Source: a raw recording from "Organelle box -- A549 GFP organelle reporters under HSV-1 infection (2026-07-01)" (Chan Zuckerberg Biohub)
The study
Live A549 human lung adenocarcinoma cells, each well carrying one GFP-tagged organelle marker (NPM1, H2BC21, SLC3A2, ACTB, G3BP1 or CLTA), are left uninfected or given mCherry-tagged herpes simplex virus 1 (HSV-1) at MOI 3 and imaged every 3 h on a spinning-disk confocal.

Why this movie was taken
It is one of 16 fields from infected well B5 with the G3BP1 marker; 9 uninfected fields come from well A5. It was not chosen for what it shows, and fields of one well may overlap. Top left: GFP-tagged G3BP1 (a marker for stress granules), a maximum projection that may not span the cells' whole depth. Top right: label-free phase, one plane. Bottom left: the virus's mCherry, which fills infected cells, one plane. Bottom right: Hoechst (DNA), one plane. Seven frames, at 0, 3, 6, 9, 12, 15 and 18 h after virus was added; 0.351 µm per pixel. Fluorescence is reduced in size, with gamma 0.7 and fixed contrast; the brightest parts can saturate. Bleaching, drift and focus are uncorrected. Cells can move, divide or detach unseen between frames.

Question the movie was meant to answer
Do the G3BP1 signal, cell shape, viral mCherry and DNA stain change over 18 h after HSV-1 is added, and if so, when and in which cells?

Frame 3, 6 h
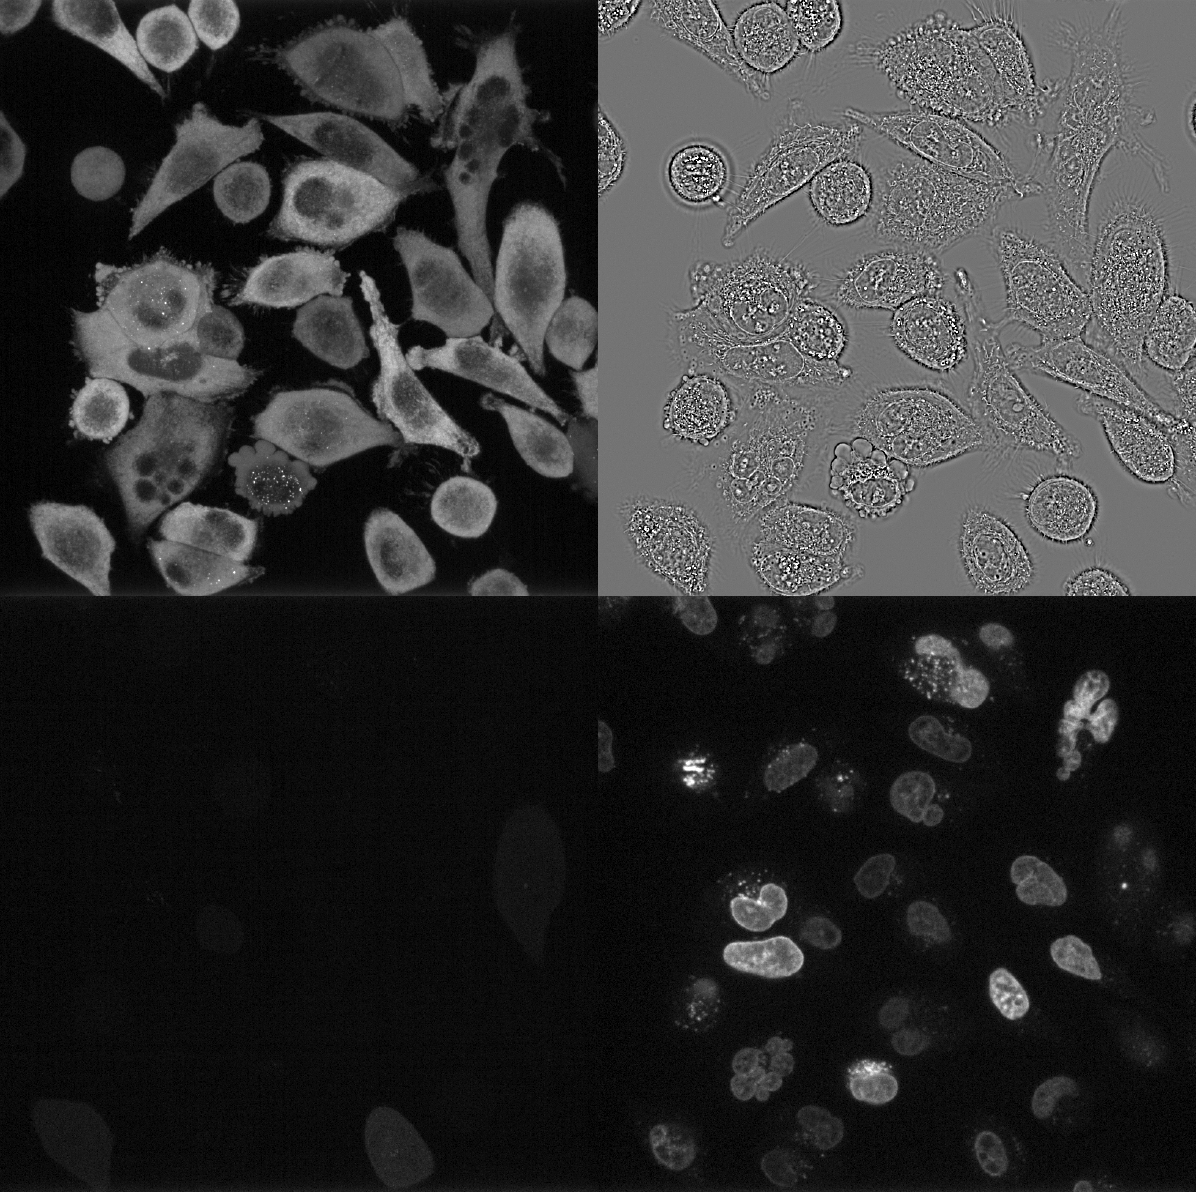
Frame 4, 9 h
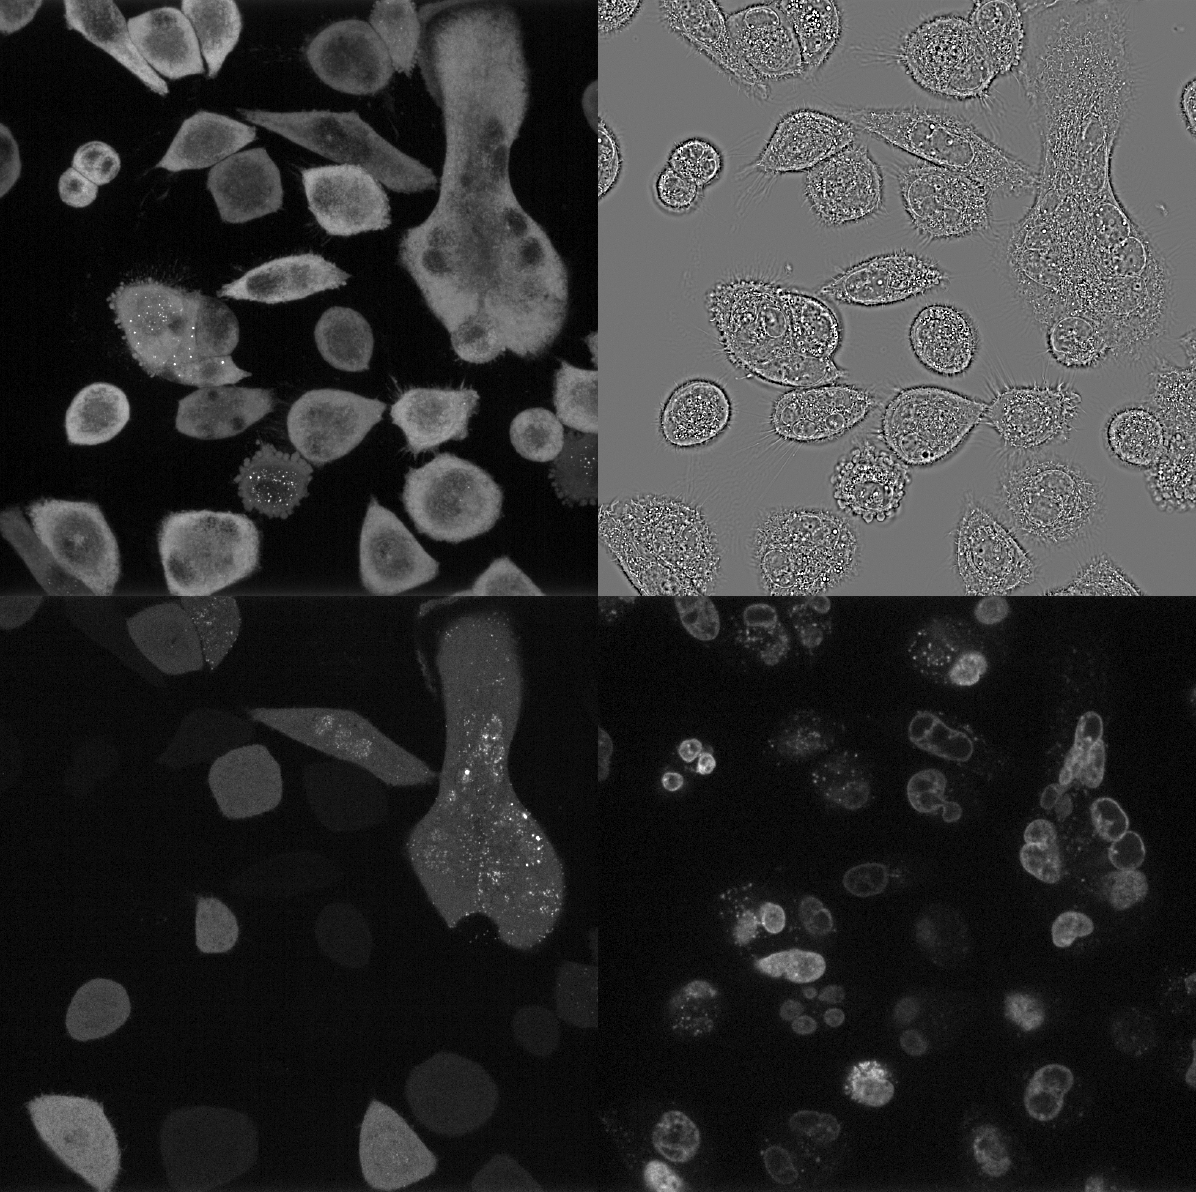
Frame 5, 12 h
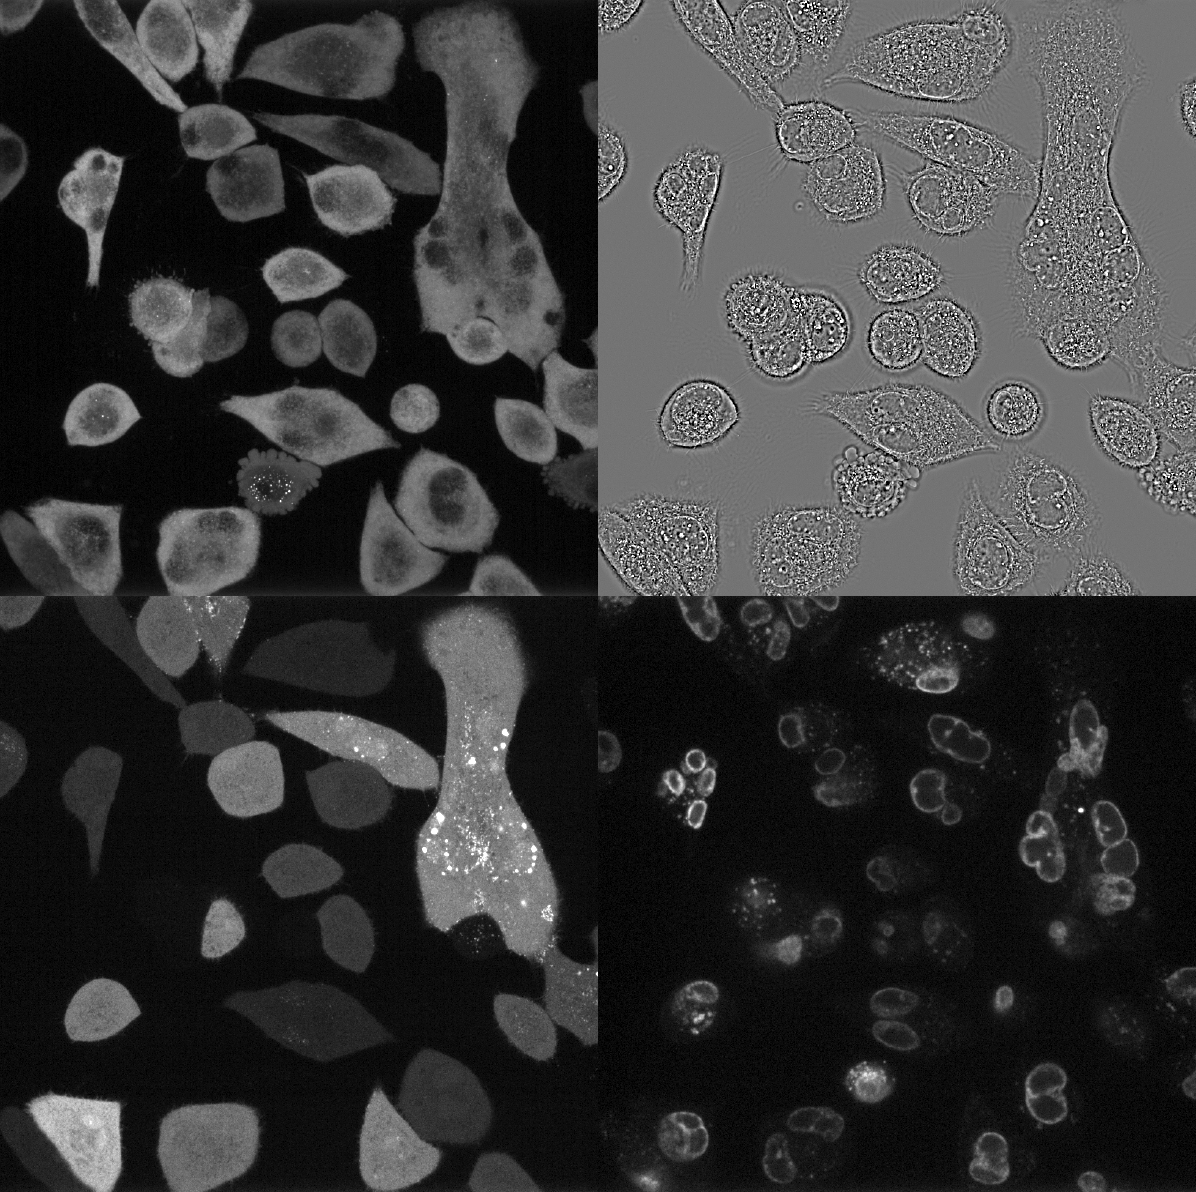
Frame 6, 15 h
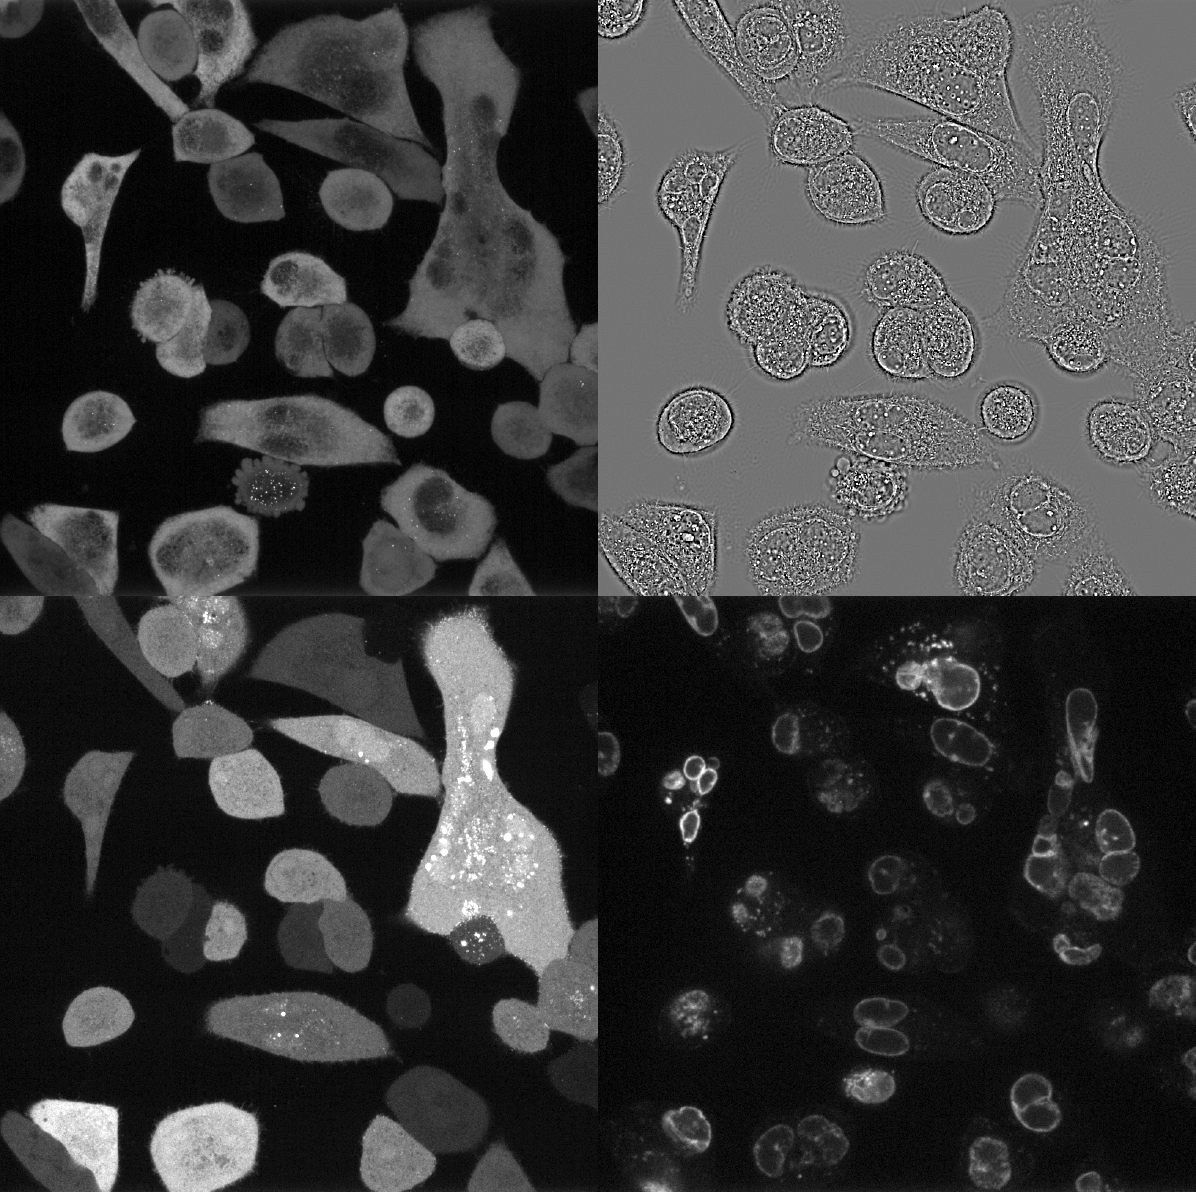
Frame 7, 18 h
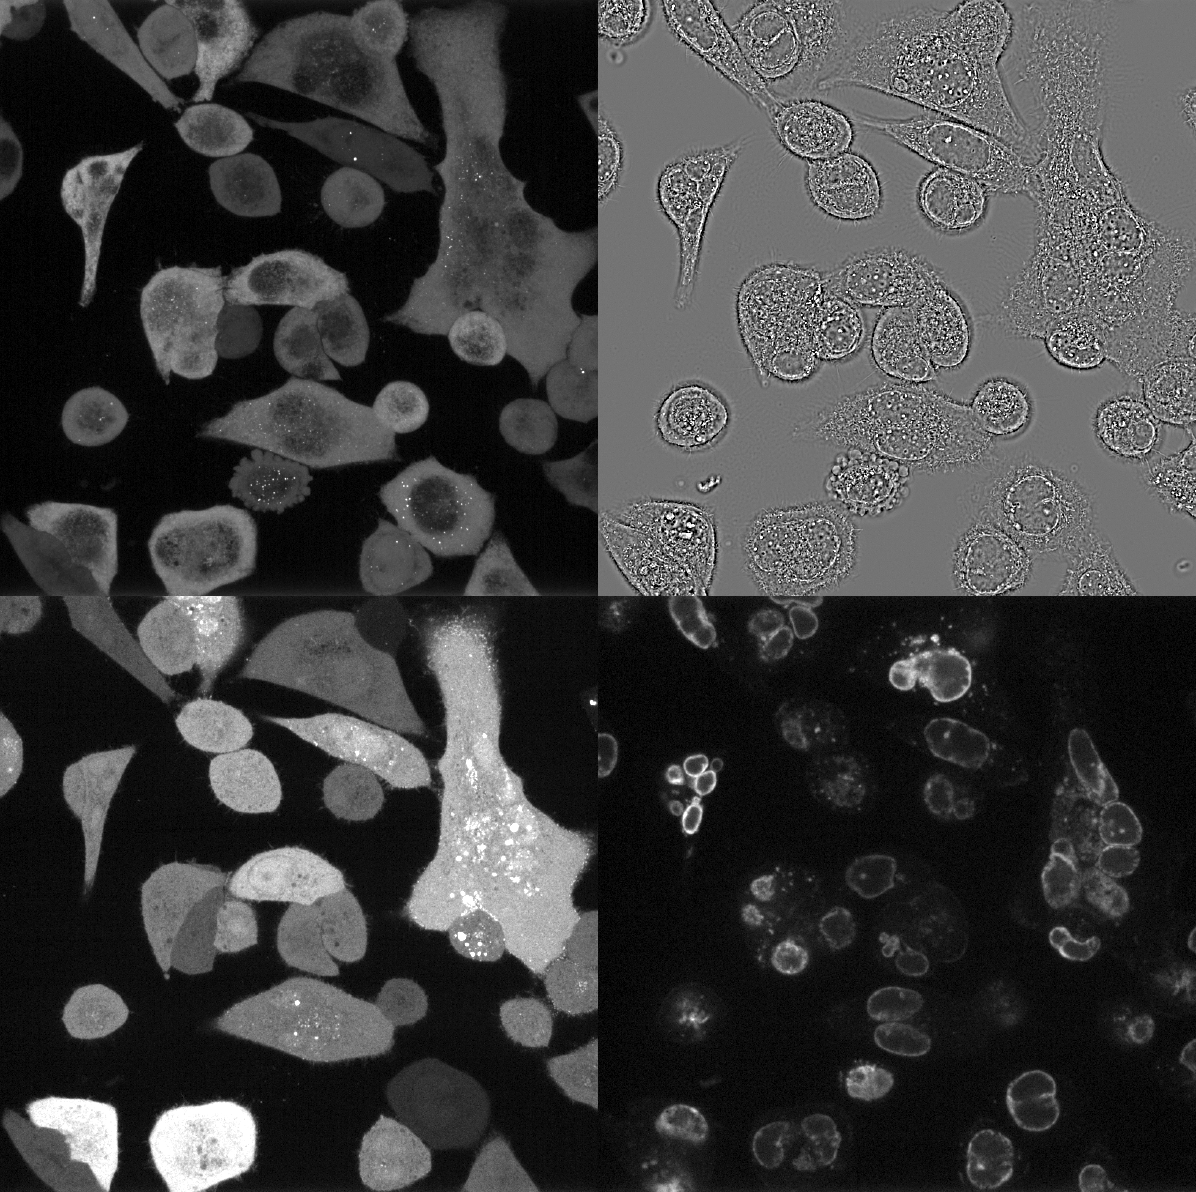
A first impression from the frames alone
Reporter stalls at a low level before G3BP1 foci appear and grow in the same cell. Seen: mCherry stays on a low plateau from 12 h while other late cells climb; small foci form around the double nucleus at 15 h and are larger and brighter at 18 h, with few matching Hoechst puncta. Known: stress granules accompany stalled translation initiation, and HSV-1 normally opposes them through ICP34.5, Us11 and vhs. Inference: a local translation arrest may have capped viral expression, with visible granules following. Scarce viral antagonists with slow expression could give the same pattern.

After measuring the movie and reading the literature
One stalled infected cell forms G3BP1 granules
In one herpes-infected lung cell the viral reporter stopped rising at a low level and small granules of the stress protein G3BP1 appeared in the same three-hour interval, but most cells compared do not show that a stalled reporter and granules go together.

HSV-1 usually stops infected cells from forming stress granules. The first reader saw one cell whose viral reporter stalled before granules of G3BP1 formed, and inferred a translation arrest.

Two needed tests fail or cannot be run. Frames are 3 h apart and the stall and first foci share one interval (12 to 15 h), so order is unknown. A link between stalling and foci was not supported: among low-reporter cells, 3 of 4 flat and 3 of 6 rising cells had foci, and over 39 cells foci did not predict reporter gain (rho 0.03, p 0.86). Translation was not imaged.

What is seen is one cell. Its mCherry was 39, 77, 83, 70 from 9 to 18 h, with a flat whole-cell sum from 12 h, while its neighbour reached 368. Foci went 3, 3, 12, 32, and do not match mCherry puncta or, mostly, Hoechst. Of 25 cells with reporter at 12 h, 3 stayed flat over both intervals and only this one had many foci. Three cells in two other fields show foci with a flat or falling last interval only. Nothing wider than these four cells is claimed.

Several measurements go the other way. Cells climb while full of foci, some cells have foci with no reporter, one lost foci as reporter rose, and 14 of 17 late-flat cells scored few foci, one wrongly. Area-binned density favours dim regions, but weakly in B_5_3, and in the main field through this one cell.

Could the data handling create it? GFP is a maximum projection that may miss depth, so flattening or refocusing could change the focus count and place cytoplasmic foci over nuclei. mCherry is one plane, so a change of plane or bleaching could mimic some flattening; neighbours in the same frames kept rising, which argues against a field-wide effect. Falling diffuse GFP inflates contrast, so 'brighter' is not established. This cell was chosen by the first reader because it looked striking, which favours coincidence.

The best reading, about 35%, is a stress or RNA-sensing response lowering expression and condensing G3BP1 together. Weak infection that permits foci is nearly as likely (30%), and coincidence is about 20%. The cause is untested.

The record has no paper. The nearest opened result, PMC10695362, already shows low viral reporter in granule-positive A549 G3BP1-GFP cells with Sendai virus; PMC13431489 shows HSV-1-induced GFP-G3BP1 granules correlating with reduced translation in HT1080 cells. What is left as new is the HSV-1 A549 time course of one cell, plus three partial cases.

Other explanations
1. Weak or late infection comes first and leaves too little viral antagonist to suppress foci, about 30%. For: two B_5_4 cells with no reporter hold 10-29 foci; B_5_4 cell g has 7, 6, 3, 2 foci as reporter rises 46, 81, 128, 144; B_5_13 dim cells have foci at 9 h. Against: the target and the B_5_3 round cell gain foci only after reporter is above background.
2. Coincidence of two common events, about 20%. For: 17 of 32 cells flatten from 15 to 18 h, foci are common in infected fields, and no per-cell test links them. Against: flat over both intervals at a low level is seen in the target only.
3. A dying or failing cell, about 10%. For: a blebbing cell has 21-30 foci and no mCherry from 9 h. Against: the target stays spread and does not bleb.
4. Imaging artefact making the plateau or the foci, about 5%; see full report.
RNase L bodies (small G3BP1 foci, A549, PMC7008361) instead of stress granules are possible within the explanation or rival 1; no marker separates them.

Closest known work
Nearest, PMC10695362 (passages opened): live A549 G3BP1-GFP cells with reporter Sendai virus. Granule-positive cells have low reporter, had it before granules and lose it over time; translation is inhibited in them. Same: cell line, G3BP1 reporter, low reporter with granules per cell. Differs: RNA virus, copy-back genomes as trigger, 30-min tracking that resolves order.
PMC13431489 (passages opened): HSV-1 MOI 1, GFP-G3BP1 HT1080 cells; granules rise at 24 and 36 h, not with UV-inactivated virus, correlate with reduced OPP incorporation, and are reduced by PERK inhibition or STING loss. Differs: cell line, later times; no per-cell viral reporter in the passages read.
PMC7008361 (passages opened): RNase L bodies in A549 after poly(I:C). PMC6821131 (opened): vhs mutants trigger PKR and granules. PMC12011305 (opened): PKR arrest of HSV-1 without ADAR1, A549 included, population assays. PMC6570482 and PMC10374626: search entries only. PMC6052315 and PMC4248931: not available.
Left as new: one HSV-1 A549 cell's reporter and focus time course, with three partial cases.

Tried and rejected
Automatic segmentation merged and split touching cells; not used. A lax focus detector scored uninfected cells as high as infected ones, so a ring-contrast detector was used. Whole-field density from it also fails to separate infected from uninfected cleanly: at 0.45, 18 h, 57, 85, 42, 65 infected versus 34, 28 uninfected, but 40-64 in all fields at 0 h (nuclear speckle and edges). A slow version gave no output. The 39-cell table is a hand-placed convenience sample with no B_5_13 cells and three zero or tiny masks (0, 0 and 43 µm² at 18 h), whose focus counts of 0 weaken its correlations. mCherry puncta coincidence was tested for the target only, not for the B_5_3 multilobed cell. mCherry bleaching and absolute focus brightness were not measured.

